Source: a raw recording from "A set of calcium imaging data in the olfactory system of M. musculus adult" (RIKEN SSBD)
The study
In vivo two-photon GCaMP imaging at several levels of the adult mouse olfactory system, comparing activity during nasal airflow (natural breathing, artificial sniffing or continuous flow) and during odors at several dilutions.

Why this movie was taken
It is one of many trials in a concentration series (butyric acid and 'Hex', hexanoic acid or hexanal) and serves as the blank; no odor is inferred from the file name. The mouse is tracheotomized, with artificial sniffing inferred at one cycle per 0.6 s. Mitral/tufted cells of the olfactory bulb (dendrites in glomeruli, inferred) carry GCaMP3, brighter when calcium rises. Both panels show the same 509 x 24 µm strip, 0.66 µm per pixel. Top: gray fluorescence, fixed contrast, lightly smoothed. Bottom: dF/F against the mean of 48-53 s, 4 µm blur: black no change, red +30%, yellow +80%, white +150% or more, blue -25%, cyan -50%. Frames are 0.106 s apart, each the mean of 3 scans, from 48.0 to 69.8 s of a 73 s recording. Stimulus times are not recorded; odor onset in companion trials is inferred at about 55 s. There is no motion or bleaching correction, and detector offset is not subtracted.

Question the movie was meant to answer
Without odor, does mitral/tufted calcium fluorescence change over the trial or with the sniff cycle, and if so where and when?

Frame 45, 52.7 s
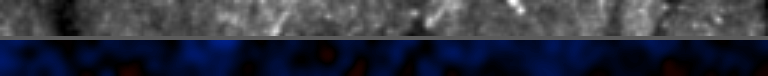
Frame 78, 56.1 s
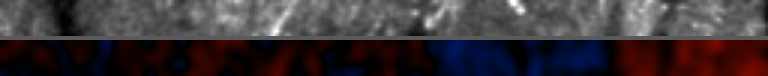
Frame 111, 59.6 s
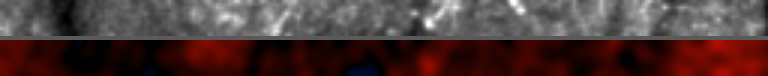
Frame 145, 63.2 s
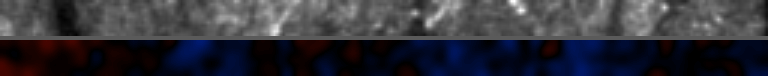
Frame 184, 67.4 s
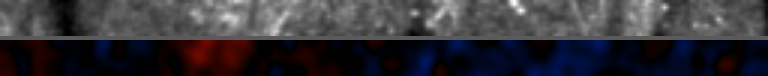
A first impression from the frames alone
Nominal blank drives a sniff-paced, sharply timed response in one glomerular territory. The frames and kymograph show GCaMP3 going from baseline swings to large pulses at about 55.2 s, repeating every 0.6 s for eleven cycles and stopping by about 61.5 s. Most of the strip stays within small swings. The start and stop are close to the inferred odor period of companion trials, and companion butyric acid trials drive this territory most strongly. Known: some glomeruli detect odors at very low concentrations, so carry-over of butyric acid could be enough. Inference: either the blank is contaminated and this is a near-threshold odor response, or these dendrites sense a valve-linked pressure or flow step.

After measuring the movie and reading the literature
"Blank" trial lights up butyric-acid-sensitive glomeruli
In one trial labelled as having no odor, the patch of mouse olfactory bulb that responds most to butyric acid switched on with sniff-paced calcium pulses for about six seconds, at the time odor is normally delivered, most likely because a trace of odor reached the nose.

Mitral and tufted dendrites in a glomerulus inherit one odorant receptor's tuning, so a blank should leave only the artificial sniff rhythm. In this one blank that holds until 55 s. Then the neuropil at the far right steps up for 11 of 11 sniff cycles and returns to baseline after 61 s. No 3-cycle window elsewhere in the strip, off the odor period, exceeds 0.124 against 0.484 here. That is seen. Its cause is not tested: there is no second blank, solvent trial, trial order or flow record.

The size needs correcting. The gray panel gives a mean near 0.40, but its black level inflates dF/F; decoding the color panel gives about 0.18, peak 0.33. Could processing have made the event? Averaging three scans (0.106 s) cannot create a six-second step confined to one region, the color panel shows it independently of gray scaling, and registration and saturation checks are clean. The excerpt shows 22 of 73 s, so spontaneous events outside it cannot be excluded. It is not strictly one territory: the band across the gap responds too, and small rises occur elsewhere.

Which stimulus? In 10 of 11 cycles the map matches early butyric acid at r 0.83 or more; 0 of 22 off-window cycles exceed 0.41, and every in-window cycle correlates negatively with Hex. Both butyric dilutions give nearly equal responses there, so far less acid might suffice; that is inference.

Against this: the match rests on the terminal bins (r=0.30 without them); the left-edge and middle butyric responses are not clear in the blank; the small rise at 190-250 lies in Hex territory. The same territory also steps weakly in 2 of 2 Hex trials, 0.16 and 0.30 in the first second against 0.32 here, which suits residual acid, solvent or weak Hex tuning alike. File numbering would place this blank before the opened butyric trials, so carry-over from them is not shown.

A flow step is less likely: regions with the strongest baseline sniff signal change little, and baseline sniff amplitude predicts the response poorly (r=0.38). But a slight general rise in sniff amplitude keeps it open.

Nearest work reports acid-tuned glomeruli responding at 100-1000-fold lower concentrations and washing against contamination; butanoic acid adsorbs in olfactometers; residual-odor responses are described. The source paper could not be read. I judge trace odor about 65% likely: ordinary stimulus delivery meeting sensitive glomeruli. The practical point concerns this file only: it is not a safe no-odor baseline for these glomeruli between 55 and 61.5 s.

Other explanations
(1) Solvent or ambient-line odor sensed by the same glomeruli, about 17%. FOR: weak step in Hex trials too, first second 0.16 and 0.30 against 0.32 in the blank. AGAINST: not constant across trials, though inhibition under strong Hex drive could explain that; no solvent trial to test. (2) Valve-linked flow or pressure step, about 13%. FOR: step present in all 5 movies; a small general rise in mean and sniff amplitude across this blank. AGAINST: regions with the largest baseline sniff signal (425-605, 0-60) change little; baseline sniff amplitude predicts the response at r=0.38 (0.22-0.48 using the other movies) against 0.93-0.94 for butyric acid; the period is unchanged. Airflow was not measured. (3) Spontaneous state change, about 3%: not seen off-window in this 22 s excerpt, but only the excerpt of a 73 s recording was available. (4) Artefact of motion, focus, saturation, averaging or display, under 2%.

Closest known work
Nearest: PMC9352350 (passages opened): acid-tuned glomeruli respond to acids at 100-1000x lower concentrations than to related aldehydes or esters; blank and solvent controls used and eductors washed to limit adsorption and inter-trial contamination. Same: extreme acid sensitivity, recognised contamination risk. Differs: sensory-input imaging; no blank response in the passages read. PMC3715246 (passages opened): carboxylic acids including butanoic adsorb in an olfactometer and partly come off later; no animal. PMC6597857 (passages opened): small post-odor responses ascribed to incomplete clearance; clean-air responses in 22/231 superficial tufted and 0/89 mitral cells; residue follows odor rather than appearing in a blank. PMC7378796 (passages opened): lines flushed with clean air against contamination. PMC13116878 (passages opened): cites airflow-driven responses in about 50% of glomeruli, general support for the mechanosensory rival. PMC7073388 (passages opened): respiration-locked fluctuations; no blank response in passages read. Left as new: only that this one nominal blank carries a butyric-acid-like map in the odor window.

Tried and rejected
Motion, saturation, repeated frames: negative. Change of sniff period: none. Hex as the main contaminant: template weight 0, negative map correlation in 11 of 11 cycles. Baseline airflow sensitivity as predictor: weak. Absolute dF/F from the gray panel: rejected as about twofold inflated. Concentration from the 0.16 weight: not attempted, since companions may be at a ceiling and the gray panel clips. Decline with trial order: untestable with one blank. Later onset in the blank (55.19 against 54.87-54.98 s for Bua): dropped, only 2-3 frames, and smaller responses cross threshold later.

